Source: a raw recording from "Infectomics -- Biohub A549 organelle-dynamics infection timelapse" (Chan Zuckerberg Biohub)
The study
An archive of live A549 human lung adenocarcinoma cells carrying fluorescent reporters, imaged in 3D over time on Mantis, a correlative label-free and light-sheet microscope, with or without flavivirus. With this marker there are 30 Zika virus fields (MOI 5, five wells) and 6 uninfected fields (one well).

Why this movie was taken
It is one Zika virus field (MOI 5) of this collection, made to follow organelles during infection; it was not chosen for what it shows and may be uneventful. Left: fluorescence, green = TOMM20 (mitochondria), magenta = pAL17 (viral infection reporter). From general knowledge, not the record, such sensors are anchored in the endoplasmic reticulum and move into the nucleus once the viral protease cuts them. Right: label-free phase of the same field, one plane. 61 frames, 30 min apart, 5 to 35 h after infection (taking the archive's 'hours post perturbation' as the first frame); 0.227 µm per pixel. Phase is missing in frames 16 and 46. Fluorescence is a projection that may not span whole cells, shown at gamma 0.7 with fixed contrast; the brightest parts can saturate. Bleaching, drift and focus are uncorrected.

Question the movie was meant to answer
Do the mitochondria, the reporter's location and brightness, and cell shape change over these 30 h, and if so when and in which cells?

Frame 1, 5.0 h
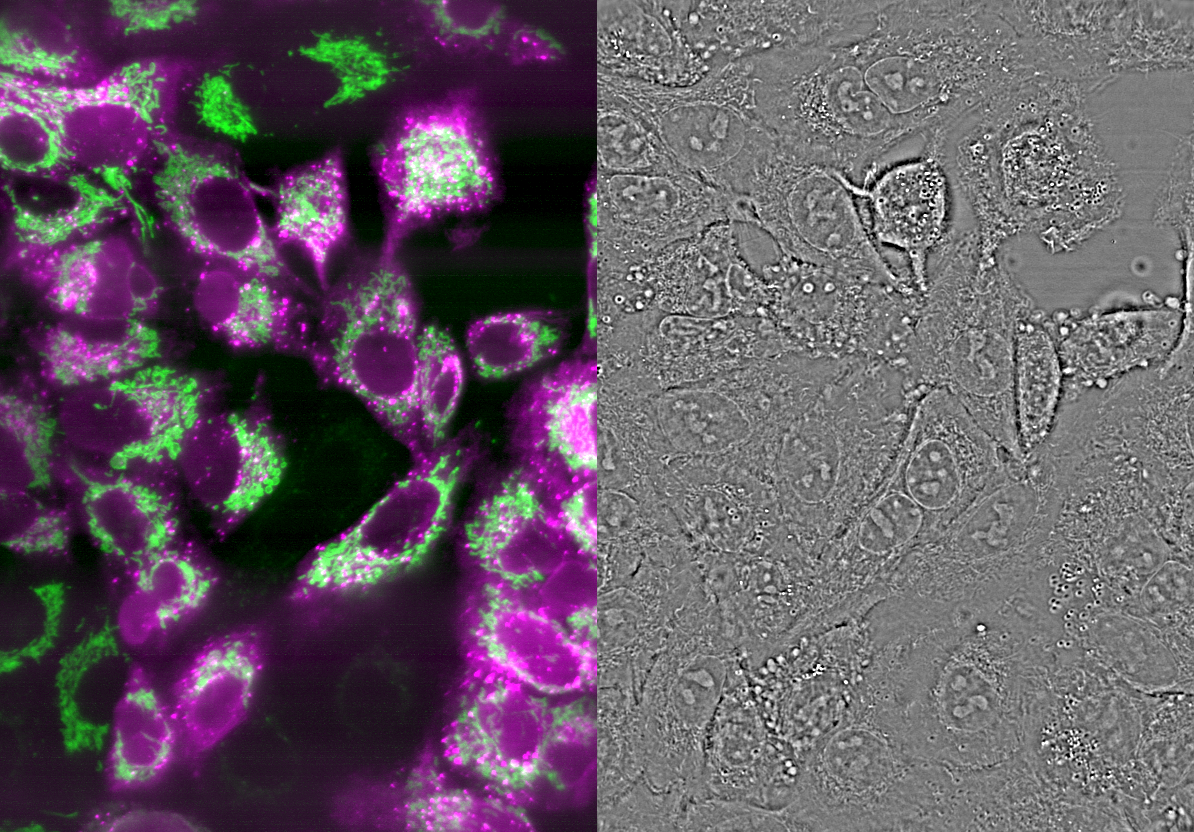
These A549 cells are a lung epithelial line in which mitochondria form a network that constantly fuses, divides and moves along microtubules; TOMM20, an outer-membrane import receptor, outlines it. Zika virus translates and replicates its RNA on the endoplasmic reticulum, where its NS2B-NS3 protease cuts the viral polyprotein. If pAL17 works like similar sensors, that protease should also free it to enter the nucleus, so the experiment asks which cells build up protease activity, and whether mitochondria and cell shape change with it.

At 5 h the layer looks largely intact: most cells are spread, with smooth nuclear outlines and distinct nucleoli in phase, although one compact cell has pulled in, leaving thin processes attached, and a cell-free gap remains. Mitochondria are mostly threadlike and gathered around or to one side of the nucleus, but one cell carries many ring-shaped ones, often a sign of stress, here of unknown cause. pAL17 lies in cytoplasmic haze and bright puncta, perhaps lysosomes or aggregates. Several nuclei already hold moderate diffuse signal; this early it may be baseline leakage or overlying cytoplasm in the projection, so it does not establish infection. Expression is uneven: some cells show TOMM20 with little pAL17, and some show almost neither, so a dark nucleus there would not mean an uninfected cell.

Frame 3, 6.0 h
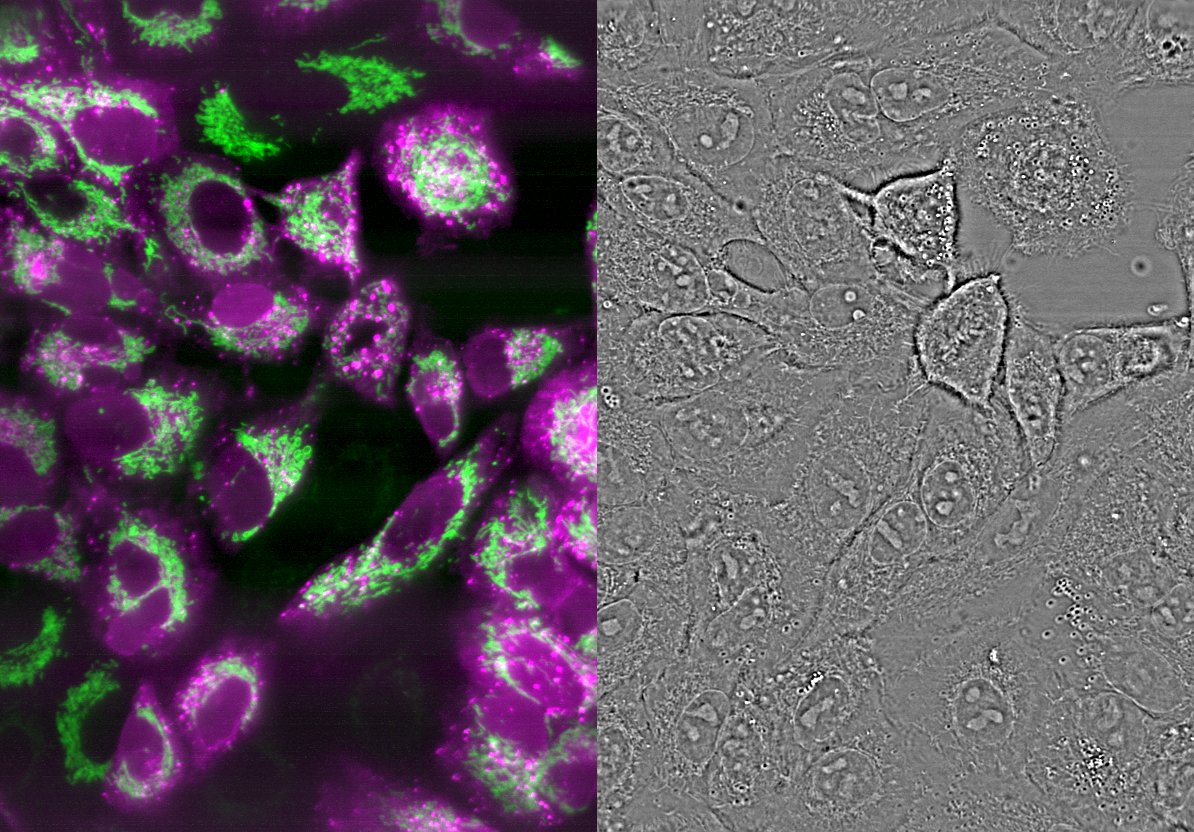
One cell in the middle of the layer appears to have entered mitosis. It still had a smooth, clear nucleus at 5.5 h, but by 6.0 h it has drawn in its edges, lost its nuclear outline and formed a bar-like structure in phase, probably condensed chromosomes nearing alignment. TOMM20-marked mitochondria now surround an irregular central zone that largely lacks both markers, while pAL17 puncta look larger and spread through the cell. Nuclear envelope breakdown would mix nuclear and cytoplasmic pools, so this redistribution is not evidence of protease cleavage. Dying cells also shrink, but there is no blebbing or fragmentation here; separation into daughters would settle it.

Elsewhere, the compact cell remains contracted but has become more angular, so it is not progressively collapsing. Ring-shaped mitochondria persist in one cell. In the mitotic cell's neighbour, nuclear pAL17 stands out somewhat more clearly, but cell and nuclear movement could explain this, and there is no layer-wide shift into nuclei.

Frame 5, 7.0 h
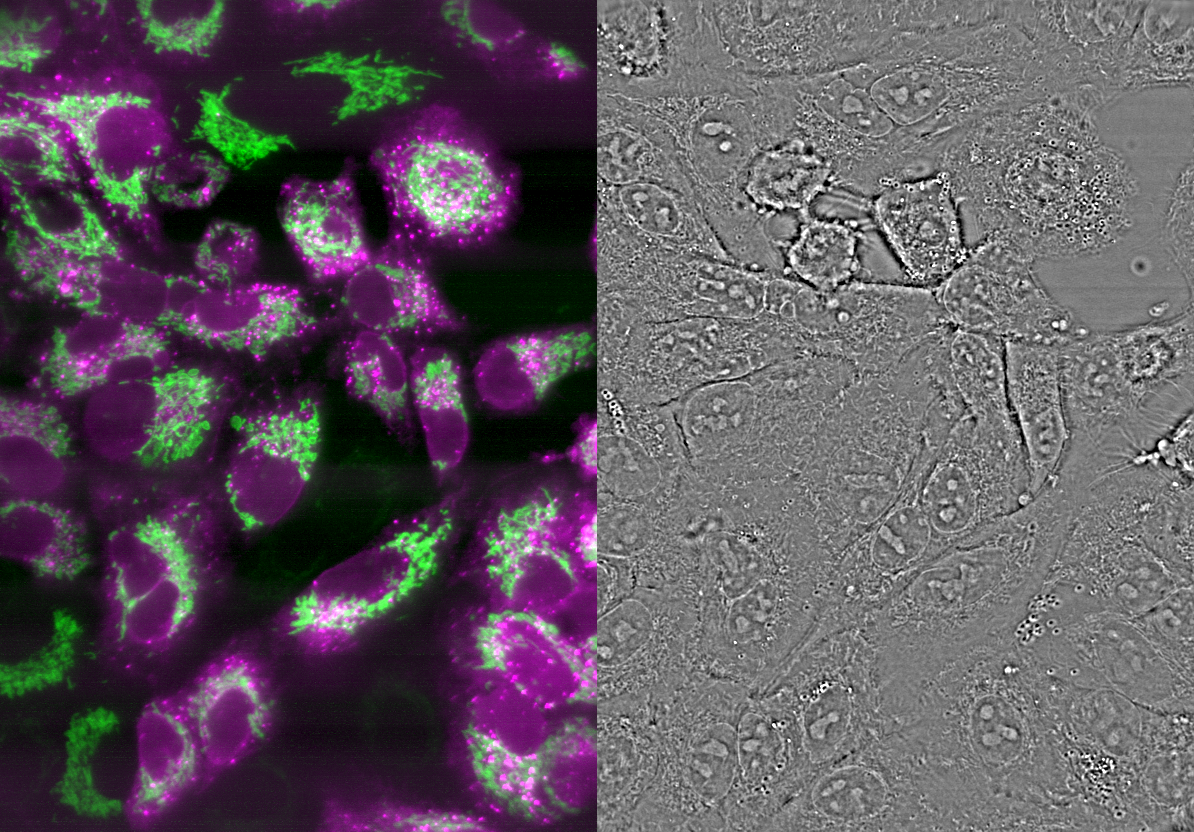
The earlier call of mitosis is confirmed: the central cell has divided, showing that cells in this exposed layer can still complete the cycle. It had split by 6.5 h, and by 7.0 h its daughters are flattening, with nuclear outlines visible again and TOMM20-marked mitochondria gathered beside the nuclei. Diffuse pAL17 fills both nuclear areas, but trapping or import of soluble reporter as envelopes re-form could explain that without protease cleavage.

A neighbour follows quickly. Its nucleus was nearly free of pAL17 at 6.0 h; it contracted and lost its clear nuclear outline by 6.5 h, and is now two small, round cells with knobbly edges. That fits division with transient cortical blebbing better than death. Its daughters offer a useful test of whether mitosis alone raises nuclear pAL17.

Ring-like mitochondria now appear in at least two nondividing cells. A cell at the field's edge has contracted, leaving fine retraction fibres, cause unclear. There is still no layer-wide rise in nuclear pAL17.

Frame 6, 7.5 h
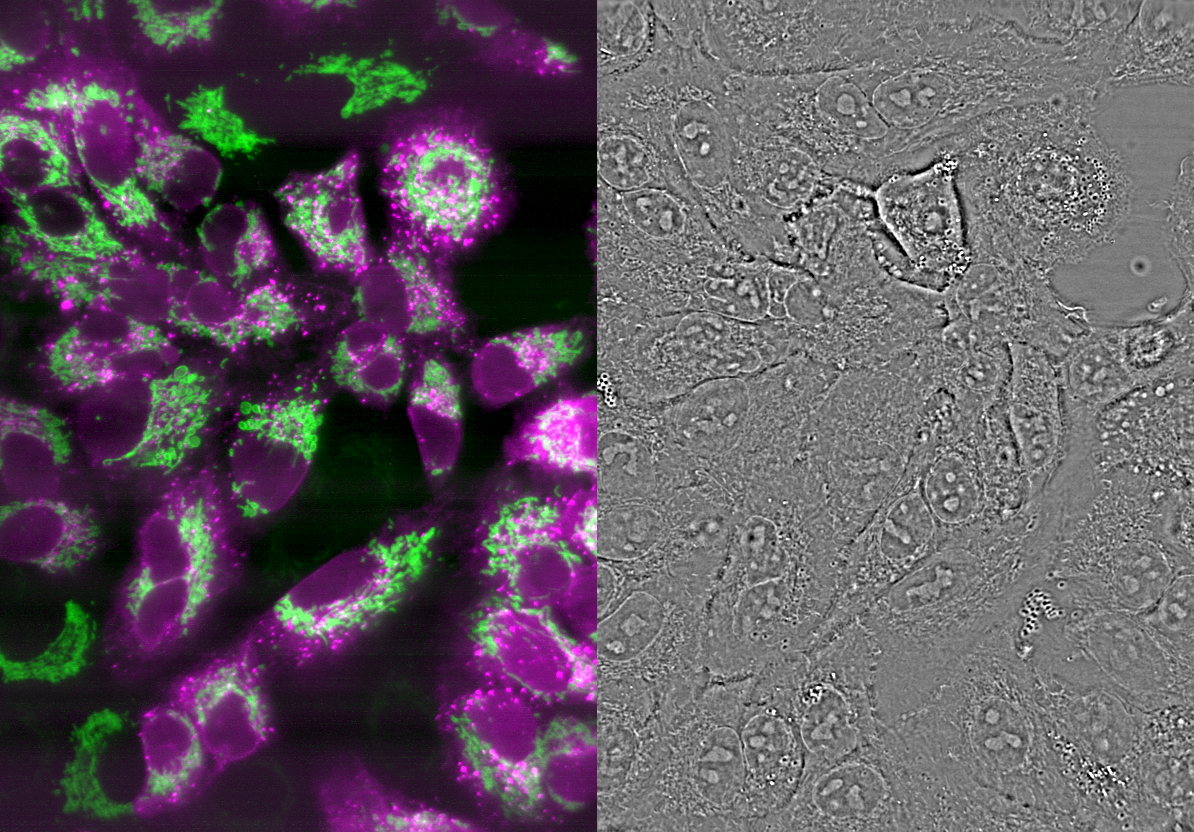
The second pair of daughters has completed the return to interphase: within 30 min both cells lost their rounded, knobbly edges, flattened against their neighbours and regained clear nuclei. This confirms division rather than death. Their nuclei now hold diffuse pAL17, although the mother's was nearly free of it at 6.0 h. Mitotic mixing followed by nuclear retention or import is therefore probably enough to raise nuclear signal, but one pair cannot exclude protease cleavage. Recently divided cells are poor evidence for infection.

Mitochondrial remodelling is more convincing. In one cell beside the dark central region, TOMM20 outlines a growing cluster of round rings next to the nucleus; its neighbour's rings look larger, and a third cell now has a few. Swelling or looping could produce them, and viral stress, light exposure or reporter expression remain possible causes.

The contracted edge cell appears to have spread back into view, with bright pAL17, so its retraction was probably reversible. The compact cell remains contracted.

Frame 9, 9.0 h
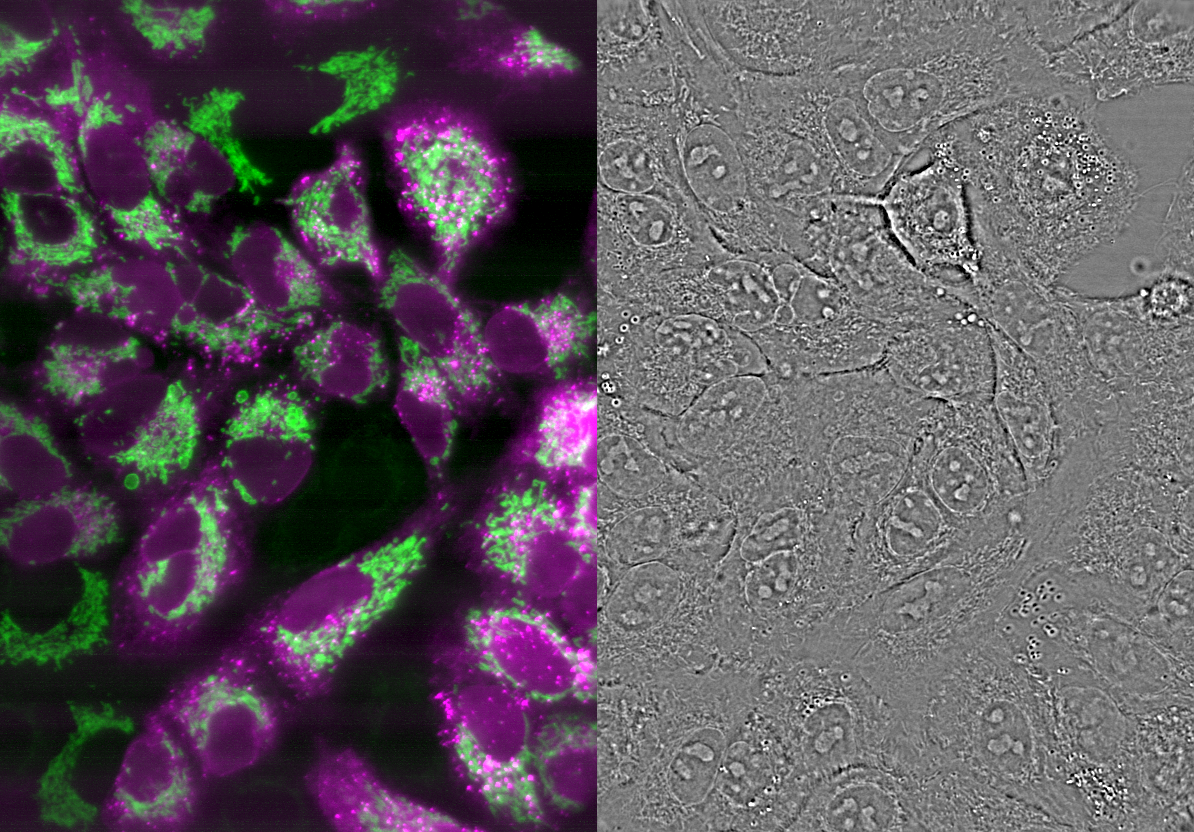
The mitochondrial rings remodel from frame to frame but do not disappear. In the cell beside the dark central region, TOMM20-lined rings are clear through 8.5 h; by 9.0 h its cluster has packed into a dense mass of short threads with only a few distinct rings. Its neighbour changes less and still carries large rings at the edge of its network. Looping, swelling or a shifting fission-fusion balance could do this, and crowding within the projection may hide some rings; nothing ties it to virus.

Two adjacent cells near the middle, probably daughters of a recent division, spread and acquire larger, rounder nuclei, as expected in early G1. Their nuclei keep diffuse pAL17 at about the level of their cytoplasm, which favours retention after mitosis over continuing cleavage.

The spindle-shaped cell's nuclear pAL17 edges upward while its cytoplasm dims, but the nucleus is still the dimmer of the two. The large cell beside the gap mixes its mitochondria and pAL17 puncta over a once-clearer nuclear zone. The compact cell stays contracted but alive-looking. No layer-wide nuclear shift has begun.

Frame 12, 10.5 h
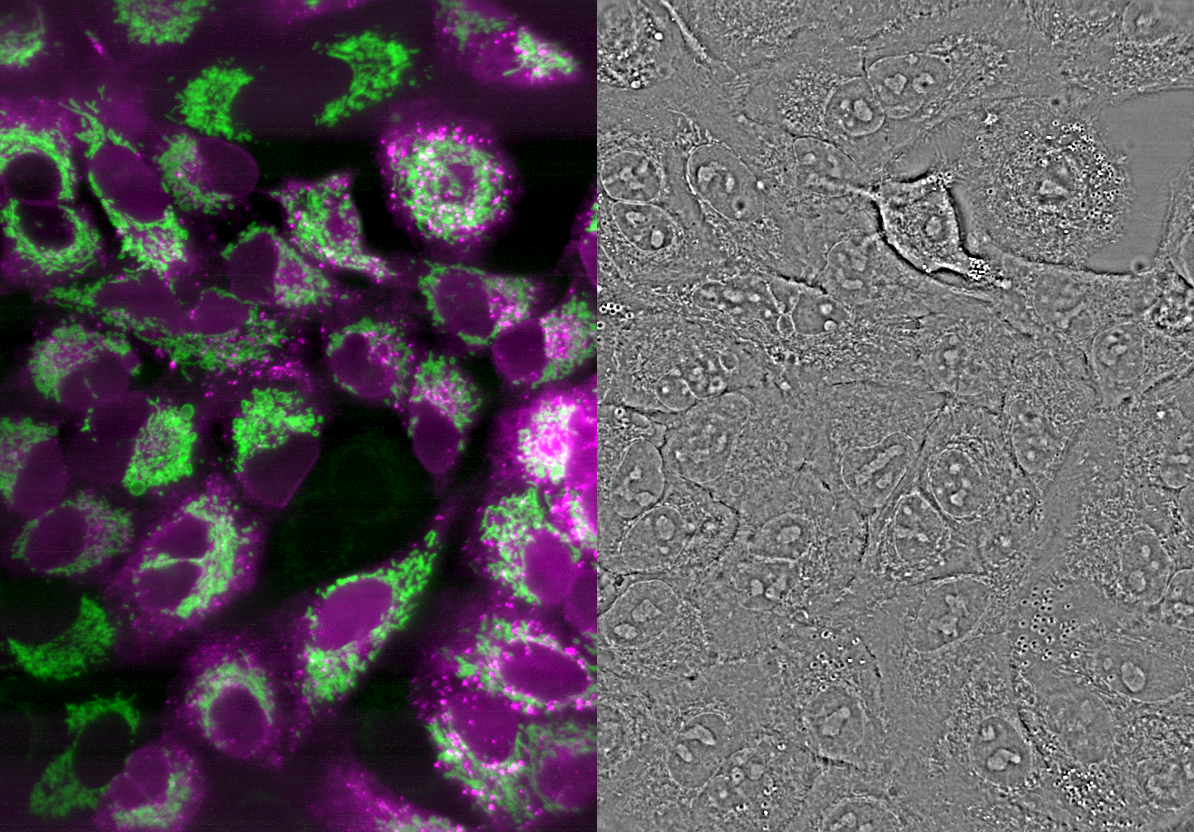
One nondividing cell now gives the first plausible sign of protease activity. In the spindle-shaped cell, nuclear pAL17 climbs steadily from about two thirds of its perinuclear cytoplasm at 9.0 h to about equal by 10.5 h, as the cytoplasm dims. A nuclear gain with cytoplasmic loss, without division, is what release from the endoplasmic reticulum should give; its nucleus also becomes rounder and less covered, so this is still tentative. A cell at the field's edge starts a similar, smaller rise (about 0.6 to 0.8), and the broad, flat cell's nucleus also stands out. Most nuclei stay dimmer than their cytoplasm.

Rings persist in the cell beside the dark region and become numerous again by 10.0–10.5 h, while its neighbour keeps large ones. Most other cells stay threadlike, so this is a feature of particular cells, and no link to virus is visible.

Cells also rearrange. The narrow cell above the dark region separates from its upper neighbour, shortens its tapered tail and gathers mitochondria at one end, as in ordinary migration. The large cell beside the gap loses its tail, and its mitochondria again encircle a central nucleus. The compact cell stays contracted.

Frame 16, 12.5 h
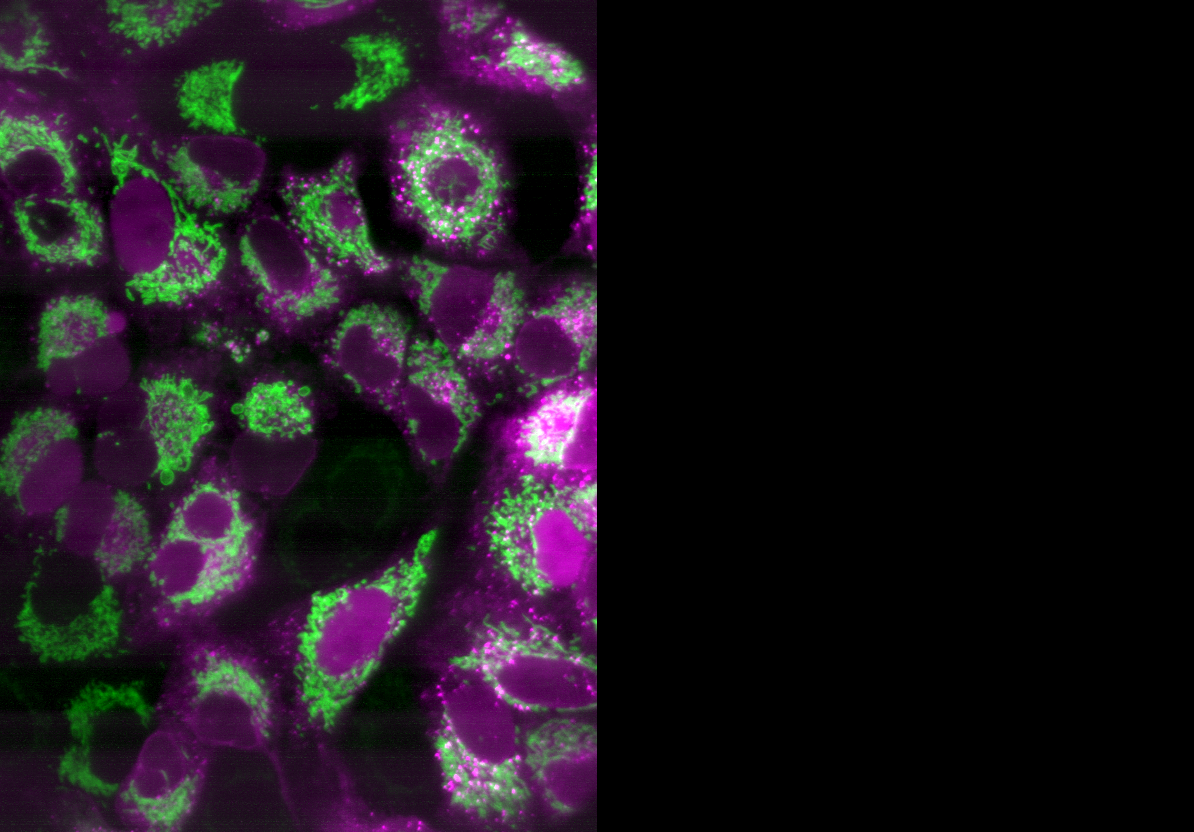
Viral protease activity probably becomes visible in several cells now. At the edge of the layer, the nucleus beside the very bright cell doubles its pAL17 ratio to cytoplasm, from about 0.8 at 10.5 h to 1.7 at 12.5 h, as haze and puncta weaken. The spindle-shaped cell does the same (about 1.0 to 1.9), and so does a cell with long mitochondria near the opposite edge (about 0.7 to 1.5). None divided, and the smooth rise over consecutive frames argues against focus or mitotic mixing. Across the field, clearly nuclear patches of pAL17 rise from about 4 to 11; two uninfected fields show three or fewer at these times. A related reporter begins to move about 8 h after dengue infection in other work [PMC9640912].

The broad, flat cell above the ring-forming cells also has a pAL17-bright nucleus, about twice its cytoplasm at 12.0 h. By 12.5 h its network and nuclear signal are gone, leaving a few TOMM20 rings and pAL17 spots. Death and detachment, or rounding above the slab, could do this; without phase I cannot choose.

Rings persist. The large cell spreads, narrowing the gap by 12.0 h. A cell at the top border has rounded by then, perhaps for mitosis.

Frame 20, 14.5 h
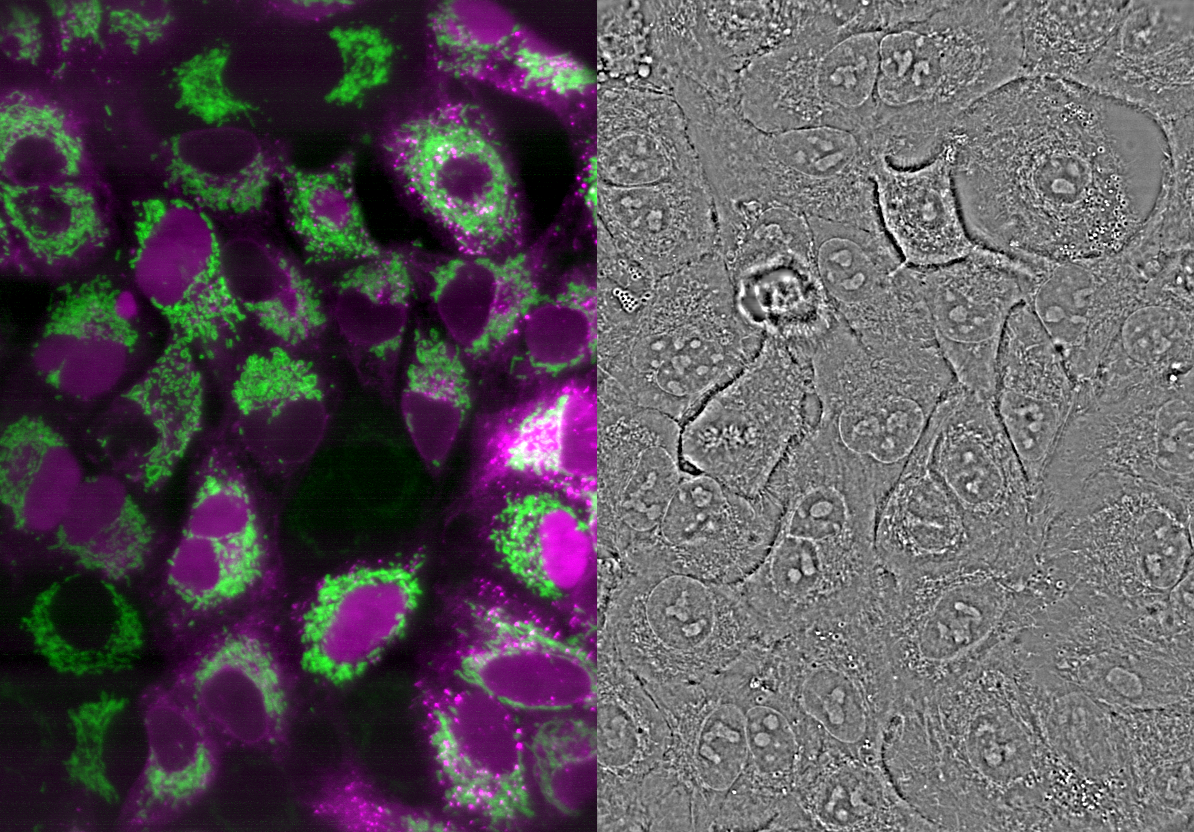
Reporter release spreads through the layer while the first released cell dies. The edge nucleus now holds about three times the pAL17 of its cytoplasm and the spindle-shaped cell's about two and a half times, as that cell rounds and retracts its tail. The cell with long mitochondria reaches nearly three, and the compact cell's small nucleus about three. A cell holding two nuclei, below and beside the dark region, follows more slowly, both nuclei brightening together past their cytoplasm by 14.5 h. Clearly nuclear patches rise from about 11 to 16, against two or fewer in uninfected fields, so protease cleavage fits, though many cells still keep the reporter outside.

The broad, flat cell that vanished was dying: at its site phase shows knobbly masses at 13.0 h that swell into coarse blebs by 14.0 h and shrink to a compact, refractile remnant by 14.5 h, with no daughters. That suggests apoptosis. Its bright nucleus beforehand makes a viral cause plausible, not proven.

The ring-forming cell closest to that site now enters mitosis. It has drawn in its borders and lost its nuclear outline, and a bar of condensed chromosomes has formed; its mitochondria have scattered into short pieces with few rings. Thus the ring phenotype did not prevent mitotic entry.

